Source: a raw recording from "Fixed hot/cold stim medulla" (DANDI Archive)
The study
Two-photon calcium imaging in larval zebrafish asks how medulla (hindbrain) neurons represent hot and cold stimuli. Optical planes were recorded one after another, each during its own run of a similar temperature sequence of about 18 min.

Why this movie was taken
It is one plane (index 7) of many from fish 95, a live 6-day-old nac -/- larva with Elavl3-H2B:GCaMP6s; it was not chosen for what it shows and may be uneventful. The single grey panel shows GCaMP6s in neuronal nuclei: each small spot is a nucleus, brighter when its neuron is active. The field may include neighbouring regions. Each of 171 frames averages 15 raw frames (6.3 s), covering 0-1068 s, so faster changes are blurred. Pixels are 0.893 µm; contrast is fixed, smoothing 1.3 px. Motion and bleaching are uncorrected, focus may drift, and orientation may be rotated or mirrored. Approximate water temperature: 24.7 °C at start; 18.6 by 78 s; 25.1 by 105 s; 24.0 by 137 s; 30.8 by 164 s; 28.7 by 195 s; 33.9 by 223 s; about 32.3 until 318 s; 18.4 by 416 s, held to 499 s; about 25 at 543-627 s; about 32 at 666-743 s; 25.5 by 810 s; 18.4 by 924 s, held to 972 s; 28.1 by 1006 s; 25.2 by 1052 s; 29.4 at end.

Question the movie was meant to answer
Does fluorescence of nuclei in this plane change with water temperature or its direction of change, and if so, where and when?

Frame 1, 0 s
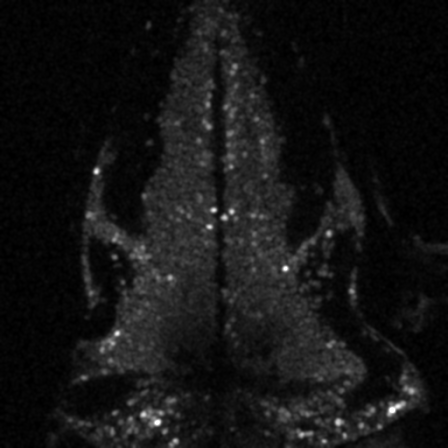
The hindbrain of this live larva is a sheet of tightly packed neurons in two halves, split by a dark midline and narrowing toward what is probably the spinal cord. At its broad, presumably rostral end, a separate band of brighter nuclei is probably cerebellum or midbrain. The paired strands and clusters beside the medulla are probably cranial ganglia and tissue around the ears.

In other larval zebrafish work, trigeminal and other somatosensory neurons detect skin temperature and pass it to hindbrain circuits, where some cells follow the temperature itself and others its rate of change, ahead of swimming output. Firing admits calcium, which reaches the nucleus and brightens H2B-GCaMP6s over seconds, so these frames report sustained rather than single-spike activity. Repeated cold and hot steps will test which cells follow level, direction, or neither.

At about 24.7 °C, before the first cooling, most medullary nuclei sit at a dim, even baseline. A few stand out: four beside the midline at mid-medulla, paired roughly across it, a very bright one at the lateral edge, and scattered cells in the rostral band. These may be tonically active or simply express more indicator; one frame cannot separate the two, and no temperature response can be claimed yet.

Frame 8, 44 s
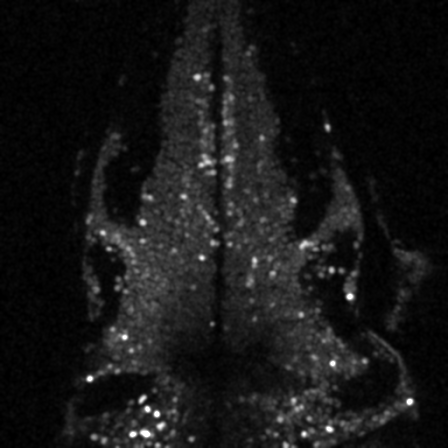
Individual neurons appear to be switching on as the water cools from 24.7 °C toward 18.6 °C, but only the later part of this interval can be read as activity. During the first 25 s, the ganglion-like tissue and the medulla's lateral edge change outline on both sides, so the focal plane is moving and different neurons are entering view. The loss of the four bright midline nuclei and the extreme lateral-edge one is therefore not evidence that they fell silent.

From about 31 s the outlines hold nearly steady, yet scattered nuclei brighten by 38–44 s: one in the broad rostrolateral hindbrain, one in the strand beside the ear, and a small group in the medulla between the midline and the ear. Most neighbours stay dim, which argues against a general signal change. Sparse calcium entry during cooling is plausible, but spontaneous firing or residual drift could also explain it; one partial ramp cannot separate cold level from direction.

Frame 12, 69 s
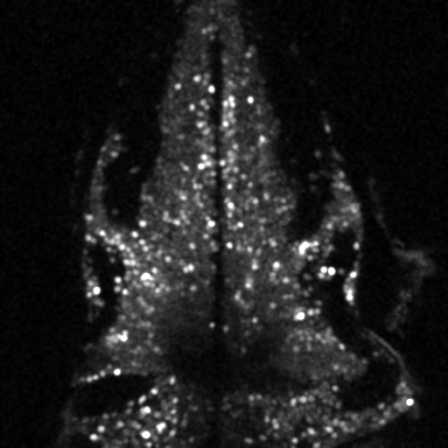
Cooling is now accompanied by broad recruitment of medullary neurons on both sides, far beyond the few cells active at 44 s. It starts locally: by 50–57 s, nuclei brighten in the lateral medulla beside one ear and along the adjoining ganglion-like strand. Cells near the midline and in the opposite half join at 63 s, and by 69 s scattered neurons are bright well toward the narrow caudal end. Many neighbours stay dim, which favours calcium entry into a subset of cells.

Sensory input reaching the lateral hindbrain and then spreading to premotor networks could produce this order, but a swim bout or arousal could also recruit so many cells. Medullary landmarks hold position, although changed nuclei in the rostral band allow for a small focal shift after 57 s.

The rostrolateral cell noted at 44 s faded by 57 s as cooling continued, so it was probably spontaneously active or drifted out of focus. Level and direction remain inseparable until the cold peak passes.

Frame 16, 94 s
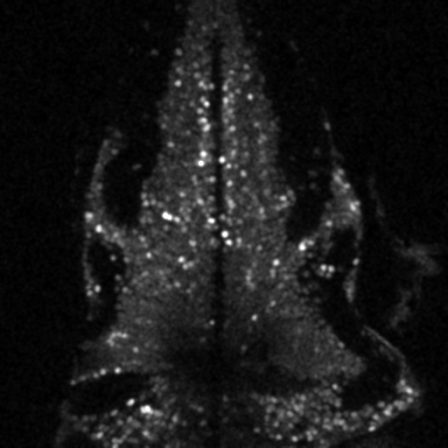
The broadly recruited medullary population now quiets as cooling gives way to rewarming, though unevenly. Recruitment peaks at 75 s, close to the 18.6 °C minimum. By 82 s many lateral nuclei beside the ears are dimmer, and by 94 s most lateral cells have faded on both sides, while the columns flanking the midline keep many bright nuclei and the water is still probably cooler than at the start. Falling calcium after cold drive ends would fit, with slow indicator decay stretching the fade. Loss beginning so near the coldest point hints at sensitivity to cooling rather than cold level, but adaptation or a finished motor episode could do the same.

Not every neuron follows. A small mid-medullary cluster brightens at 75 s and stays bright. A midline cell that was dark through the earlier cooling switches on at 75–82 s beside an already bright neighbour and persists at 94 s. It came on before rewarming, so warming did not start it; a delayed or longer-lasting cold response fits better.

A bright rostrolateral cell disappears abruptly by 82 s and the rostral band changes pattern, so a focal shift probably contributes; the later cold steps must confirm the response.

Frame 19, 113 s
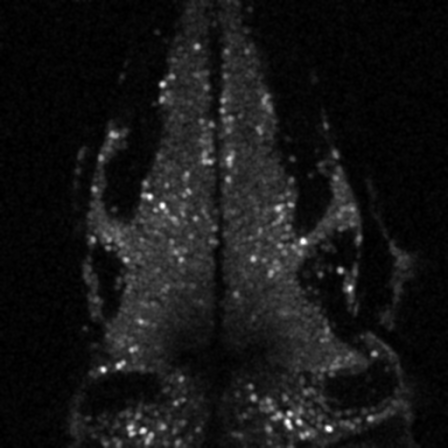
The medulla's cold-recruited activity subsides further as the water returns to about 25 °C, though only the first step of this decline can be read as falling calcium. By 101 s, nuclei in the columns flanking the midline dim sharply on both sides, while the ear outlines and several midline cells remain recognisable. Reduced cold drive plus slow indicator decay fits, as does the end of an arousal or swim episode.

From 107 s the tissue shifts relative to the focal plane: the rostral band, ear margins and ganglion strands all change shape. The disappearance of the persistent midline cells is therefore not evidence of silencing. At 113 s bright nuclei stand out in both lateral halves beside the ears and along the caudal edge. They may be warming-responsive, but many have probably just entered view; the coming heating steps can test this only if the plane holds.

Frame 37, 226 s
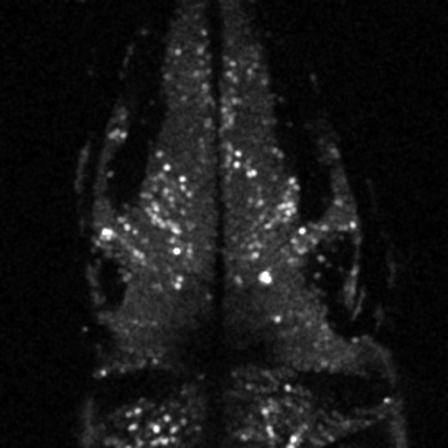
Heating now recruits a bilateral population in the lateral medulla, and recruitment is strongest near the 33.9 °C peak. At about 24 °C the midline clusters glow in near-mirror columns, but by 151 s, with warming under way, the lateral medulla is nearly silent. This weakens my suggestion that the lateral nuclei at 113 s were warming-responsive.

Recruitment starts abruptly within the ramp. At 157 s nuclei are streaked along the body axis, which suggests the larva moved, and by 163 s, near 30.6 °C, neurons light up in both lateral halves and in the ganglion-like strands. A swim or struggle may therefore have contributed. By 170 s the activity has sorted into oblique bands running from beside each ear toward the midline, and these stay lit as the water eases to 28.7 °C. The midline columns fade meanwhile, but the plane moves too.

The clearest evidence comes between 201 and 220 s: with roughly matching outlines, the bands' share of bright nuclei about doubles on both sides as heating continues. They are still brighter at 226 s, when the ear margins also change. Heat drive, probably via trigeminal input, fits, as does arousal, especially since cooling recruited this region too. A very bright group rostral to one band persists from 176 s through the partial cooling and reheating, hinting at sustained activity. The coming 32 °C hold should help separate level from direction.

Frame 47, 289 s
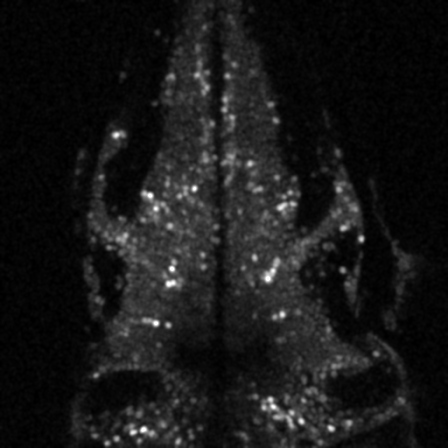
The heat-recruited lateral population stays active into the warm hold, but how it adapts cannot be read past about 245 s. Until then the medulla's outlines hold roughly steady, and the oblique bands remain bright on both sides as the water eases from 33.9 °C toward about 32 °C. Persistence through slight cooling argues against a purely warming-driven signal, although slow indicator decay could sustain the glow for part of this time.

By 258 s the bands thin, but the ear margins and rostral cells change shape too, and by 270 s different tissue appears outside one ear. The thinning therefore mixes possible adaptation with neurons leaving the plane. The transverse row of rostral hindbrain neurons that emerges has probably entered view. Likewise, the very bright group beside the midline opens into a short chain of cells by 276 s.

From 276 to 289 s the plane is steadier: scattered lateral neurons beside both ears and paired rostral clusters stay bright. This fits tonic firing or a warm-level response; the next cooling can help distinguish them.

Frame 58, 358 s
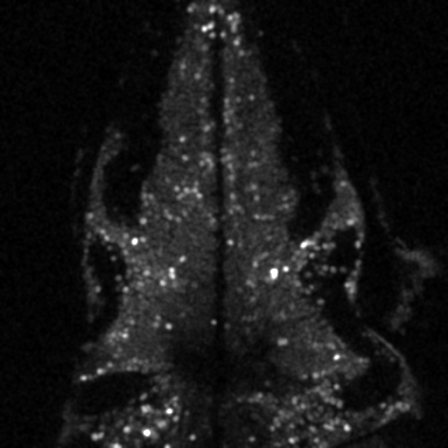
Lateral medullary neurons hold their activity through the rest of the warm plateau, then dim as cooling begins. While the plane is steady, from 289 to 314 s, clusters beside both ears stay bright at about 32 °C, which favours a sustained warm-level signal over one driven only by warming. A near-mirror pair of neurons flanking the midline is active without any temperature step; one member brightens and dims repeatedly between 289 and 333 s while the other varies less, so spontaneous or motor-related activity is possible.

The lateral clusters remain visible at 333 s, but have faded on both sides by 346 s. Loss of heat drive fits, but the caudal tip, rostral bands and tissue outside one ear also change, so different neurons are in focus; the bright caudal group has probably entered view.

Broad medullary recruitment like that at 69 s has not appeared, although the water is falling, probably still above 25 °C. This weakly favours cold level over cooling direction for that earlier response, with the shifted plane as a caveat.

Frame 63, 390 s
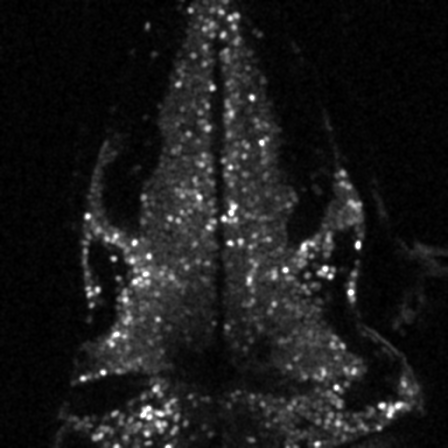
Cooling again recruits hindbrain neurons on both sides, now that the water has probably fallen below about 25 °C. The build-up is gradual: from 364 to 371 s, a few cells beside the midline and next to the ears brighten. The ear margins and ganglion-like strands strengthen by 377–383 s, and by 390 s many nuclei are bright along the caudal midline columns. This near-repeat of the 69 s response supports a cold-related drive. Because cooling was under way well before this rise, a cold threshold or level fits better than cooling alone, though delayed integration or arousal remains possible. Midline cells join early, which weakens my suggested lateral-to-midline spread.

Meanwhile, very bright, roughly paired neurons in the lateral medulla fade from 371 s while a close neighbour stays bright, perhaps losing warm drive.

Ear outlines and many individual nuclei hold position, favouring calcium entry, but tissue outside one ear and the rostral band still change, so some cells have probably entered or left focus. The coming 18.4 °C hold will test persistence.

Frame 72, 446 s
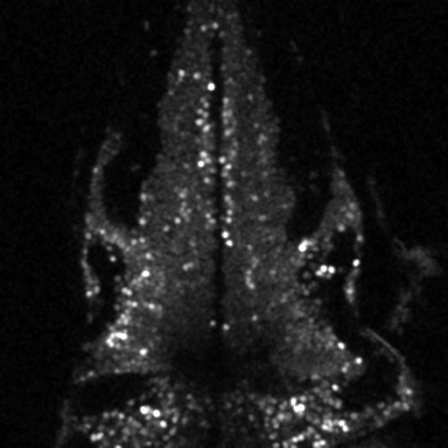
Medullary neurons reach their second cold-recruited peak as the water arrives at 18.4 °C, then quiet although the cold is held. Between 390 and 415 s many more nuclei brighten through both halves to the caudal tip, and the rostral hindbrain and the band beyond it brighten too; recruitment is greatest at 408–421 s. By 427 s many are slightly dimmer while their positions and the ear outlines still match, so calcium is probably falling. By 446 s only about a third as many medullary nuclei are bright.

This weakens my preference for a sustained cold-level signal: neurons that respond to cooling only once it is cold enough, or adaptation of a cold-driven input, fit better. In larvae cooled to about 11 °C, hindbrain calcium stayed raised until rewarming (PMC8996001), so a direct effect of cold on calcium handling would not by itself explain a fade during the hold. A finished arousal or swim episode remains possible.

Not all cells quiet: paired columns beside the midline and a cluster near one ear stay bright, and one midline cell lights up between 427 and 446 s. From 433–440 s, however, the midline pattern, the rostral band and the ear margins change, so a focal shift probably exaggerates the late fading and may have brought some midline neurons into view.

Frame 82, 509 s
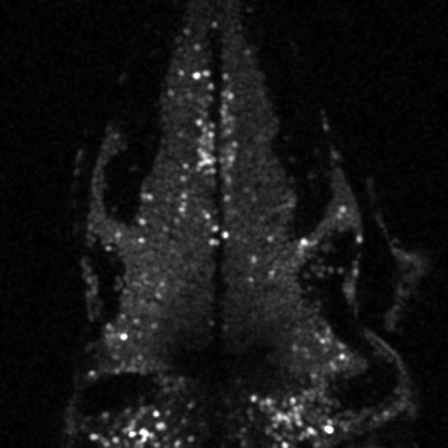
The medulla stays mostly quiet through the rest of the 18.4 °C hold, so cold alone does not maintain the broad recruitment that peaked around 408–421 s. Remaining lateral neurons beside one ear thin between 446 and 477 s, but the rostral band also changes pattern, so fading calcium and loss of focus are mixed. The compact midline cluster that stands out caudally by 477 s may likewise have entered view.

The steadier stretch from 477 to 496 s is more telling: the water is still cold, yet most nuclei remain dim. This strengthens a transient response to reaching cold, or an adapting input, over sustained population-wide cold-level coding. One midline neuron is an exception and stays very bright throughout. The same position also lit up at the first cold minimum, and it was dark in a similar plane at 50–57 s, before the water reached its coldest. A lasting cold-linked signal in this cell is therefore likelier than constant firing or rich indicator.

By 509 s, as rewarming begins, two nuclei brighten across the midline from that cell while nearby nuclei hold position. Calcium entry is therefore plausible, perhaps from cold offset or warming, but spontaneous or motor-related firing could also explain it.

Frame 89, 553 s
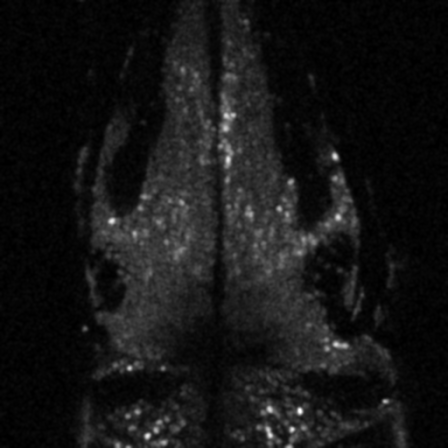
Midline neurons on the two sides switch activity during rewarming, before the lateral medulla is recruited near 25 °C. From 509 to 521 s most nuclei hold position while the bright midline cell dims sharply, as the water rises from about 20 to 22 °C, and its partners across the midline brighten strongly. A third neuron, in the dimmed cell's half, peaks at 528 s. The same midline cell was bright around the first cold minimum and faded as the water warmed, so loss of cold may be what silences it here. Left–right hindbrain alternation accompanies turning in other larval work (PMC10171858), so a motor role remains possible.

The plane shifts by 540 s, with changed ear margins and rostral cells, so the later disappearance of the partner cells cannot be read as silencing. Between 547 and 553 s, many lateral neurons brighten on both sides in one step, though the water is probably already near 25 °C. A delayed warming response is possible, but so is swimming or arousal: nuclei are streaked along the body axis, suggesting the larva moved, and the midline column thins on one side, suggesting further drift.

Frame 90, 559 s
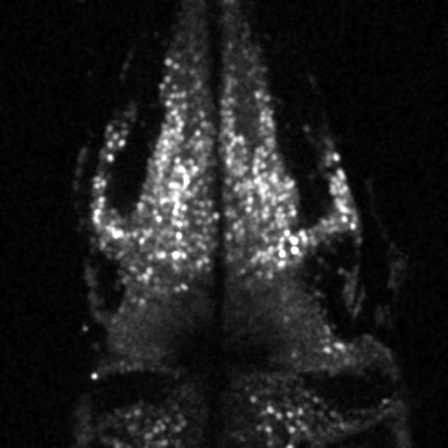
Neurons throughout the medulla now become active almost together, in both halves and along the ganglion-like strands beside the ears. Within one 6.3 s frame, densely packed nuclei brighten from the ear level well toward the caudal end, where most were dim at 553 s, while the tissue just rostral to them stays dark. The limited lateral brightening at 553 s was probably the leading edge of this event.

The water is holding near 25 °C, and nuclei at 553 and, less strongly, 559 s are streaked along the body axis as if the larva moved. So abrupt a burst therefore fits a struggle, swim or arousal state better than graded temperature coding, although a delayed response to the completed rewarming is possible. It also differs from the earlier cold recruitment: that built up over tens of seconds and included the rostrolateral hindbrain and the rostral band, which do not brighten here. Cold and this burst therefore probably engage populations that only partly overlap.

The ear outlines largely hold, favouring real calcium entry, but the rostral band loses a row of bright nuclei and the bright midline chain is no longer distinct, so a focal shift probably contributes. Whether this fades at constant temperature will help distinguish these explanations.

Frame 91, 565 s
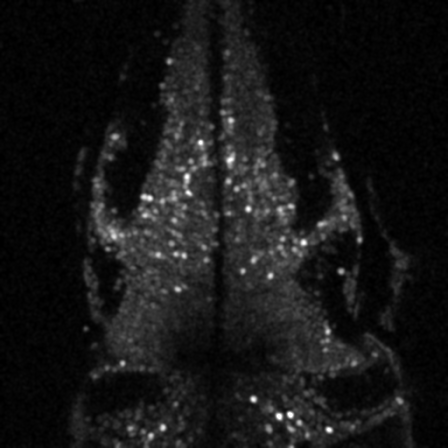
The medulla's near-synchronous burst collapses almost as abruptly as it began, although the water stays near 25 °C. Within one frame, neurons in both halves and along the strands beside the ears dim, most completely toward the caudal end, and the mid-medulla loses about three-quarters of the burst's rise. Several landmarks stay put, including a lateral caudal nucleus and a short transverse row at ear level, so some of the loss is probably falling calcium. Scattered nuclei at and just caudal to ear level remain brighter than before the burst, as slow indicator decay would predict. A brief event at constant temperature fits a struggle, swim or arousal episode better than temperature-level coding, though a transient response to the completed rewarming remains possible.

Changed rostral cells, ear margins and tissue outside one ear show that the plane moved between these frames, so part of the loss is probably neurons leaving focus. The bright cells now beside the midline may likewise be newly in view, and the collapse cannot be used to time neural inactivation.

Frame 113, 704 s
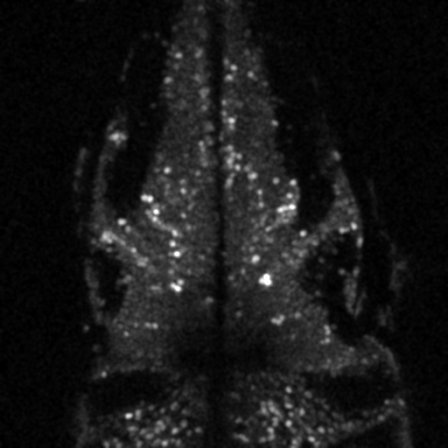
Lateral medullary neurons are recruited again by heating, in much the same bilateral pattern as the first heat steps. By 591 s the broad burst is gone and most of the medulla stays dim through 647 s, so that event was transient. At 653 s, as the water nears 32 °C, lateral neurons on both sides and the ear-side strands brighten together within one frame, with nuclei streaked along the body axis. Movement therefore probably accompanies the onset, as at 157–163 s.

By 660 s the wider activity has receded, leaving oblique chains of nuclei running from beside each ear toward the midline. They remain bright at 678 and 704 s on the steady plateau, which strengthens the case for a sustained warm-level signal over one driven by warming or a motor bout alone. With similar tissue outlines at 119–145 s and about 24 °C, the lateral medulla held far fewer bright nuclei, so focus does not explain the difference. A very bright group rostral to one band returns by 678 s, resembling the one first seen at 176 s.

Midline columns are bright on both sides at 591–609 s and weaken by 660 s, as during the first heating, but the plane moves between 635 and 660 s. They are no weaker at 264–314 s on the first warm plateau than at 25 °C in similar planes, so heat suppression is not needed to explain this. Scattered caudal neurons join by 678–704 s, perhaps through slower recruitment.

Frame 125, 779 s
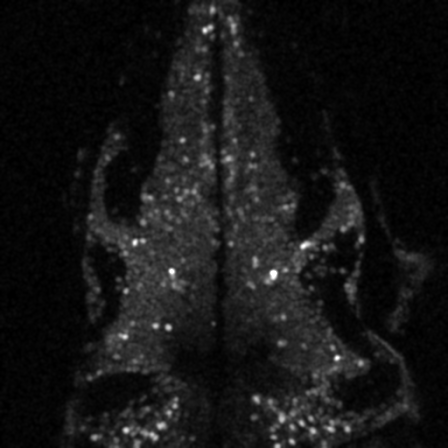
Lateral medullary neurons stay active through the rest of the 32 °C plateau, then lose activity as the water cools toward 25.5 °C. From 704 to 729 s the oblique chains beside both ears remain bright, which again supports a sustained warm-level signal. They thin by 741 s, before cooling should have begun, but the ganglion strands and midline columns change too, so this step is probably mostly a focal shift. From 741 to 766 s the plane is steadier: nuclei at the medulla's ear margin persist into early cooling, with the band on one side dimming slightly. Both sides are faint by 779 s. Falling heat drive with slow indicator decay fits, but altered ear margins and caudal nuclei mean drift probably exaggerates the final loss.

The very bright rostral neurons, in roughly paired groups across the midline, outlast the bands, although their membership changes. This weakens my link between them and heat: some may be tonically active or rich in indicator. No broad cold-type recruitment has appeared during this early cooling.

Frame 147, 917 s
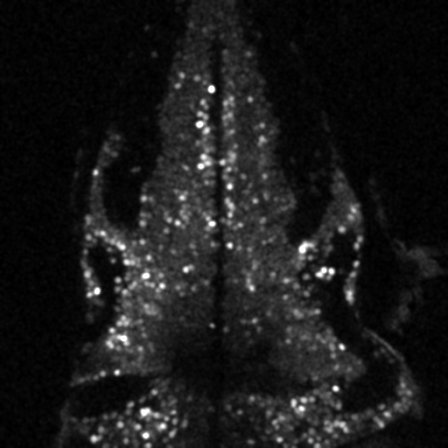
Hindbrain neurons are recruited on both sides for a third time as the water approaches 18.4 °C, which strengthens the case for a repeatable cold-related drive. The fall from 32 to 25.5 °C had left the medulla mostly quiet through 848 s, so cooling alone is not sufficient; a cold threshold, or cooling within the cold range, fits better. The strand beside one ear strengthens by 892 s and the midline columns from about 898–905 s, near 21 °C. By 917 s, neurons in both columns, around the ears and in the rostrolateral hindbrain are bright, more strongly on one side. This build-up differs from the abrupt burst at 559 s, although arousal or swimming could still contribute.

The response is weaker than the first: in a closely matching plane at 75 s, about two to three times as many medullary nuclei were bright. Adaptation across repeated cooling could explain this, as could a small difference in focus.

The ear outlines and a midline pair hold position from 873 s, favouring calcium entry, but the caudal tip changes, so focus is not constant. One very bright rostral neuron dims gradually after 779 s, partly reviving the link with heat, whereas its counterpart vanishes by 804 s, possibly through drift. The cold hold can now test whether this activity adapts.

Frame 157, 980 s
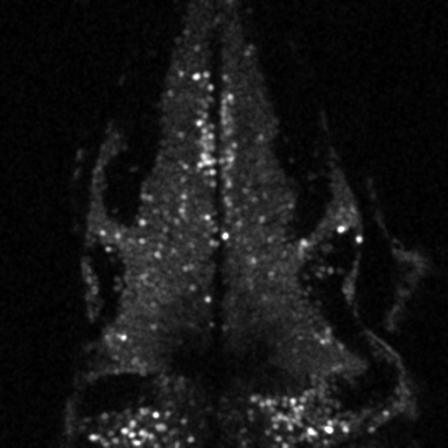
Cold-recruited hindbrain neurons level off as the water settles at 18.4 °C, then partly quiet while it is still cold, echoing the second cold step. Recruitment fills both halves by 930–936 s and eases from 949 s; by 967 s about half the bright mid-medullary area and most of the rostrolateral activity is gone, before rewarming could explain it. A bright rostrolateral nucleus and a pair nearer the midline fade gradually in place, so calcium is probably falling rather than the cells simply leaving focus. The repeat favours adaptation or a response to entering the cold range over sustained population-wide cold-level coding, although recurring arousal could mimic it.

Some neurons follow another course. The columns flanking the midline barely weaken, and a rostral midline neuron that appears by about 936 s persists. A midline cell, dark at 924 s, switches on at 930 s and stays bright through 980 s, at the same position as the cell lit around the first cold minimum and at 446–509 s. Lasting cold drive is therefore likely in this cell. Two cells in one ear-side strand strengthen by 961–980 s; their rise begins in the cold, so warming did not start it. Changes in the rostral band and caudal midline suggest some focal drift, which may exaggerate the fading at 980 s.

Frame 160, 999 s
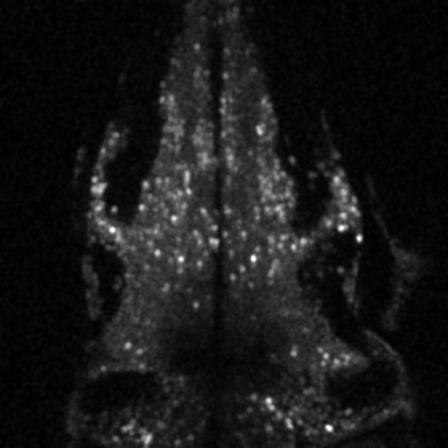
Rewarming from the cold hold now recruits lateral medullary neurons and the ganglion-like strands beside both ears. At 986 s the lateral medulla is still quiet; by 993 s nuclei brighten in both strands and lateral halves, and by 999 s they form dense bilateral groups, as the water climbs steeply toward 28.1 °C. The rise begins well below the 32 °C plateaus, so absolute heat is an unlikely trigger. Nuclei at 993 and 999 s are streaked along the body axis, so the larva probably moved, and a swim or struggle set off by warming or cold offset fits well.

Similar streaking with lateral and strand recruitment came during warming at 157–163 and 653 s and just after it at 553–559 s. Movement-linked activity therefore tends to follow warming in this larva, which leaves a purely sensory warming response unproven.

Near the midline, the cell that was bright through the cold fades after 986 s while a pair across from it brightens at 993 s. These are the same positions, at nearly the same stage of rewarming, as the switch at 509–521 s, so it is probably tied to leaving the cold. The midline columns dim too, perhaps losing cold-period drive. Persistent ear-side nuclei support calcium changes, but the altered rostral band and ear-level tissue by 999 s suggest some focal shift.

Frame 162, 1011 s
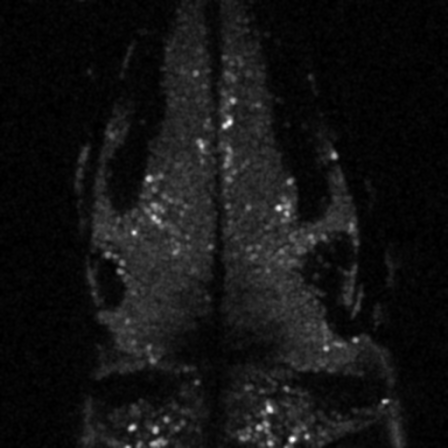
The neurons recruited by rewarming begin to quiet as the water reaches its brief peak near 28.1 °C. By 1005 s, nuclei in both ear-side strands and the caudal medulla have dimmed, while a short chain in one lateral half and a bright caudal pair in the other stay lit, so the loss is selective. Falling calcium after a transient warming or cold-offset response fits, as does the end of a swim or arousal bout. The burst at 559 s also collapsed within seconds, so brief recruitment after a cold hold has now occurred twice.

The further change by 1011 s is mainly a focal shift: the caudal medulla broadens, and tissue outside one ear and the rostral band change to resemble 170–195 s. Focus therefore shifts with temperature, and appearances or disappearances of the oblique lateral bands must be judged between similar planes. By that test the bands are present but weak now, with far fewer bright nuclei than at about 32 °C, which is what a warm-level signal would predict. They were stronger at 195 s at a similar temperature, soon after hotter water, so earlier heat or movement also matters.

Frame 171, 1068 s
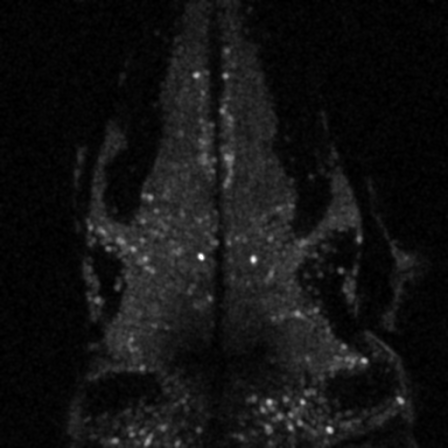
Lateral medullary neurons are only weakly active around the brief 28.1 °C peak and fade as the water cools to 25.2 °C. From 1011 to 1030 s the plane is fairly steady and the oblique bands beside both ears stay visible, but with far fewer bright nuclei than on the 32 °C plateaus. They thin by 1049–1055 s as the columns flanking the midline come up on both sides. The ear-side tissue changes from 1043 s, so the columns' return may reflect focus rather than any release from heat.

By 1068 s the water has been reheated to 29.4 °C, yet the bands are almost gone, no brighter than in a similar plane at 635 s. They may need hotter water or more time than these last seconds allow, so this argues against a response to any warming rather than against heat sensitivity. Two neurons in near-mirror positions at ear level brighten, one sharply within the last frame. They match the pair that fluctuated at 289–333 s in a similar plane, so they are probably newly active rather than newly in view.

Overall, transient recruitment on reaching cold is the most repeatable response, and a warm-level signal in the lateral bands holds up between similar planes; possible motor activity leaves direction coding unresolved.

